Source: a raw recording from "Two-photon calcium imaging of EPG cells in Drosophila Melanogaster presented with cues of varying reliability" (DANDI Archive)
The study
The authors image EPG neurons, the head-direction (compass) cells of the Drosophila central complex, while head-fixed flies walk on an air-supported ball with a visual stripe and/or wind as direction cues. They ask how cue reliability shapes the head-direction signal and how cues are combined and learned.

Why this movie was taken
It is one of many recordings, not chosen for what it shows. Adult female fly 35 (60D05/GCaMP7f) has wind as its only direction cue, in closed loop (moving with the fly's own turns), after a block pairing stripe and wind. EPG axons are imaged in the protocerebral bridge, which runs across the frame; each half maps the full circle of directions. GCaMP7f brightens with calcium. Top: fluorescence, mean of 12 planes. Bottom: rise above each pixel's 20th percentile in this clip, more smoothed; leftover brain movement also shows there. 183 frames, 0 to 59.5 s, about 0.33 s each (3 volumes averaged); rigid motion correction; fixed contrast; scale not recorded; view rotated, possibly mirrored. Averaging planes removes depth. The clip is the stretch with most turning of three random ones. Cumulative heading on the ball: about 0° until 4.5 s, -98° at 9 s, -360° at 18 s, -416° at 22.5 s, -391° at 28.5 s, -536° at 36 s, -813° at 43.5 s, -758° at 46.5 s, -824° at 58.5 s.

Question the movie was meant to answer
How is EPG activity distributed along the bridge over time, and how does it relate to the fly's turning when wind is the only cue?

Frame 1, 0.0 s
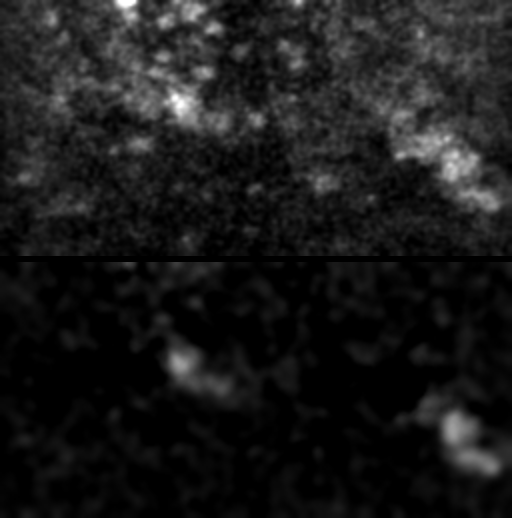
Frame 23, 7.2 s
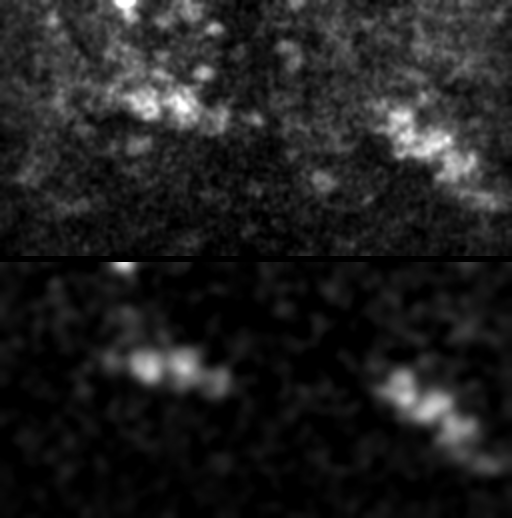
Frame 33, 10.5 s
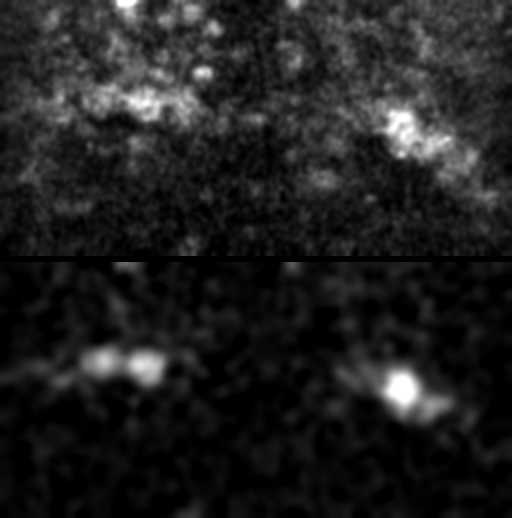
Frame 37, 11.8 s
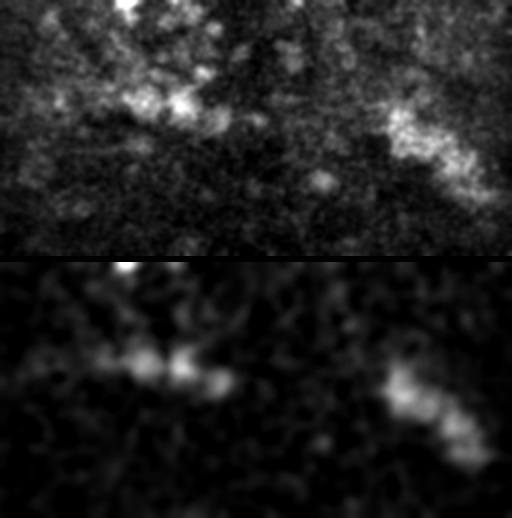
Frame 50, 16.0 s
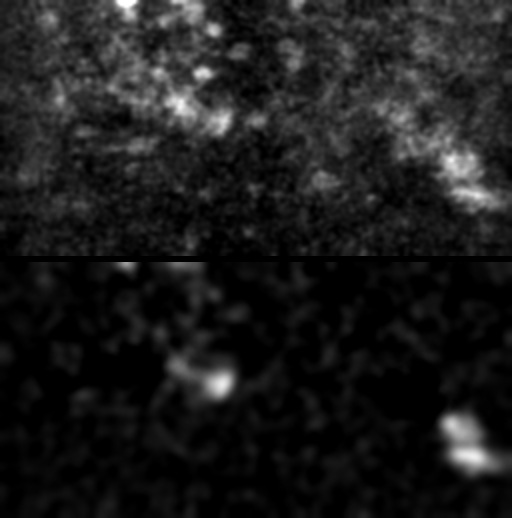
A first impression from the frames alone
Counter-turns move the compass fully, but forward turns do not accumulate. Frames: the ball turns about 824° net, yet the paired bump stays within about four glomeruli and is never seen to travel once round. The listed counter-turns (22.5-24, 25.5-27, 43.5-45 and 51-52.5 s) all carry it backward, and the notes put the totals at about 234° of turn and 200° of bump movement. Forward turns also start it moving, but backward slips near 10, 33-36 and 40-43 s cancel them. Established knowledge: PEN input should rotate the bump both ways, and a reliable closed-loop cue should keep its offset stable. Inference: a learned wind association may pull the bump back toward part of the map, or PEN gain may differ between the two directions. The notes report a steadier offset before pairing in the same fly, but that clip had less turning.

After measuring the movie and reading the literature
Wind-only compass made no lap despite turning
In one 60-second clip from one fly guided only by wind, the brain's compass signal usually shifted with turns (19 of 28 turning steps) yet made no full lap while the fly turned more than twice round; whether it treats the two turn directions differently is undecided, because only four steps went the other way.

Tests that would settle the cause were not possible: nozzle position is not in the clip, and offset strength was not compared with a turning-matched null. What follows is one 60 s clip of one fly.

EPG compass neurons carry paired bumps along the bridge; in a cue-locked fly each bump should go round once per full turn. Here the fly turned 824° and the bump ended about 150° the other way, without a lap. The first reader was right about that. Halves agree (0.98), brain motion is negligible, and the decoder recovers the stripe movie: 273° for 249° of turn. But the bump covers five and a half to six and a half of eight glomeruli, not four, and some forward turns move it far (36-39 s).

The bump follows turns (r = 0.62; best shifted control 0.29): 4 of 4 counter-turn steps moved it back and 15 of 24 forward steps moved it forward. Whether the directions differ in gain is undecided. Without drift the gains are 0.30 and 0.95; at matched 40-80° steps, 0.24 (n=9) and 1.41 (n=2). With a drift term the difference is not significant (0.54 v 0.75), and one gain plus drift fits best at two of three lags. None of five other movies shows a significant difference; fly 37 leans the same way.

The best explanation, at about even odds, is weak anchoring to the wind with drifting self-motion integration. Offset strength is 0.07, against 0.80 before pairing in the same fly, but that clip had little net turning. Step gain is no evidence: stripe gives 0.63 too. The contrast lies in accumulation, which falls with longer windows here and rises with the stripe. Drift in darkness (PMC5440168) and poor integration of slow turns (PMC9286743) are known. A learned pull has only marginal support; a wind fault is untested.

Could the data handling produce this? Plane averaging dims parts of the map, and three-volume averaging blurs fast moves, but seam crossings are visible and ball speeds of at most about 71°/s (1.5 s averages) leave little room for a lap within one 0.33 s frame (inference). Heading was available only every 1.5 s, which limits gain and lag estimates. Excerpting matters most: this is about a fifth of the block, chosen for most turning among three stretches, so it may overstate poor tracking.

The source paper already reports variable accuracy between flies and drift without air. Left as new: one instance. Fly 41 also made no clear laps, but its decode is unreliable. Whole blocks at full rate, with nozzle position and both turn directions, would decide.

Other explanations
1. Direction-specific gain (PEN asymmetry is one untested cause), about 20%. For: 0.30 v 0.95 without drift; 40-80° steps 0.24 v 1.41; gap grows with lag; fly 37 leans the same way. Against: 4 backward steps; difference CI includes zero with drift; equal above 80°; 0 of 5 other movies significant.
2. Wind delivery fault or an effectively absent cue, about 12%. Untested: no nozzle record.
3. Learned map pulling the bump back, about 10%. For: drift depends marginally on bump phase (R2 0.49; null95 0.45). Against: any bounded trace regresses to its middle; heading 0.39 (null 0.48), offset 0.43 (null 0.43). A cue that moves with the fly's turns should make the bump lap (established knowledge).
4. Decoding or labelling limits, about 8%: dim seam, right end near frame edge, weak-vector frames. Against: seam seen lit; halves agree; stripe movie decoded correctly.

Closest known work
Nearest: PMC12321575 (source; opened, passages). Same cells, cue and metric; accuracy varies by fly; drift without effective wind. Left as new: only this one clip's cancelled net turning and the unresolved direction contrast.
PMC9286743 (opened, passages): fly-based model; poor integration below 30-60°/s, citing Seelig and Jayaraman 2015; noisy weights give drift and side bias. Differs: model, darkness.
PMC5440168 (opened, passages): EPG bump tracks turns in darkness with slow drift; PEN turn signals. Differs: no wind.
PMC4704792 (Seelig and Jayaraman 2015): not in the open collection, not read.
PMC9729112: abstract opening only; does not address this.

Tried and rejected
Hidden laps across the dim seam. Brain motion. Zero-lag gains (r about 0.3; peak at 0.45 s). Step gain 0.61 as proof of under-integration (stripe gives 0.63). Pure threshold on slow turns. Pull towards a heading. Fly 41 as a replicate (left -209°, right +136°).

